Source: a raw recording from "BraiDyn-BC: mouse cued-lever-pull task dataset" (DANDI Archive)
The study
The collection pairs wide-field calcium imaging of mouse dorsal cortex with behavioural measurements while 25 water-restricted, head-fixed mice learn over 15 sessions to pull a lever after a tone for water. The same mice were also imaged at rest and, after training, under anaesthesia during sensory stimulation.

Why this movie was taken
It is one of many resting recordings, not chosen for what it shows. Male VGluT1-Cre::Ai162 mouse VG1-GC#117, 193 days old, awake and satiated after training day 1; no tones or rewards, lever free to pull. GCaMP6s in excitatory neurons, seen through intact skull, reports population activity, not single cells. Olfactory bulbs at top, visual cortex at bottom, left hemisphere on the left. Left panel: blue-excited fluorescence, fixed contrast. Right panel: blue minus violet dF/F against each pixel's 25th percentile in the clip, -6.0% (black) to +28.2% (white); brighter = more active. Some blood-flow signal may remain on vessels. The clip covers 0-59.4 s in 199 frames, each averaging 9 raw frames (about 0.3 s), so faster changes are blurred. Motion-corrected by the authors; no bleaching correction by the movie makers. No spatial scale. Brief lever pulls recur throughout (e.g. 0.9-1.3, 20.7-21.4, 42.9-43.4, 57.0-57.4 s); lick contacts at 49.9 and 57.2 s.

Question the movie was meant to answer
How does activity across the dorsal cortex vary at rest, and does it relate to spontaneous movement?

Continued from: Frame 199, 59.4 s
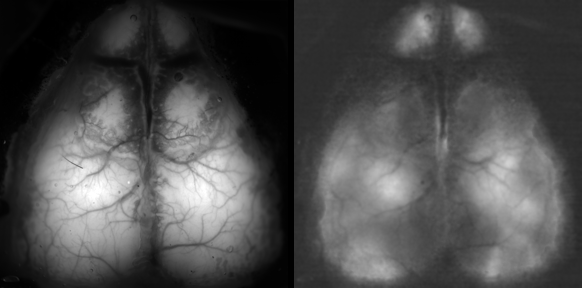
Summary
The dorsal cortex works here as a linked sheet: GCaMP6s in excitatory neurons reports largely bilateral activity that moves among frontal-motor, somatosensory and visual areas, probably through callosal, thalamic and arousal-related drive. With the body nearly still, visual cortex pulsed at 4.2, 5.4 and 6.3 s, and the whole cortex passed from a near-global rise (7.5 s) to a deep trough (9.0 s). Two patterns then recurred. Brief frontolateral bursts at 12.3, 13.8, 35.4 and 52.2 s, with a weaker one at 38.1 s, arose within about 0.3 s; those at 12.3, 38.1 and 52.2 s ended in frontal suppression, probably from inhibition or lost drive, with blood inflow possibly adding. Longer responses around 15, 21, 31, 36, 43, 50 and 57 s came with pulls and body movement. They settled into paired medial patches, probably trunk or hindlimb somatosensory or parietal cortex, often with visual cortex, while frontal areas faded first. Most began with a midline sinus signal. A further event began at 59.1 s. The olfactory bulbs rose with the patches and decayed later.

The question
The movie largely answers both parts. Resting activity varies strongly and regionally within a second: compare the quiet cortex at 0.0 s, the frontal burst at 13.8 s and the posterior patches at 51.0 s. The link to movement depends on the area. Averaged over 2 s, patch activity follows body load closely (r about 0.9), while lateral frontal cortex hardly does (about 0.3). All broad patch responses (15.0-16.2, 21.0-24.0, 31-33.6, 36-38, 43-46, 50-51.6 and 57.3-59.4 s) had recorded pulls. The pulls at 0.9 and 7.5 s, made with little body load, lacked lasting patches, so the patches follow movement of the body more than pulling. Frontolateral rises at 27.9, 29.7 and 48.0 s occurred with the body still. Cause is not established, and residual blood signal or brain motion in depth contributes.

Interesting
1. Frontolateral bursts recur with changing left-right dominance. Those at 12.3 and 52.2 s had no pull, one shared its frame with a pull (13.8 s), and one came just before a pull (35.4 s). They could reflect face or forelimb commands, or the abnormal synchrony known in some GCaMP lines, though none was reported in VGluT1-driven (Slc17a7-Cre) Ai95 mice (PMC5604087). Brief frontal bursts also appear in resting recordings of three other mice of this line. I am confident they recur, but unsure of the cause. Test with face video, EEG and faster imaging, comparing other indicators.

2. The sinus brightens at broad-response onset (clearest at 30.9 s), before the patches peak. Body movement may squeeze venous blood or move the brain in depth; sideways shift is negligible. Most dural vessels constrict during locomotion in other mice (PMC4181491). I am fairly confident, since it recurs with recorded pulls. Test with abdominal electromyography, separate violet and blue traces, and GFP-expressing control mice.

3. The olfactory bulbs follow body movement (r about 0.75 with load) and outlast frontal cortex (25.2, 51.9 and 58.8 s), but change little at bursts. Faster breathing or sniffing with movement could explain this; respiration rises with locomotion in other mice (PMC6893036). My confidence is moderate. Test by recording respiration, then blocking nasal airflow.

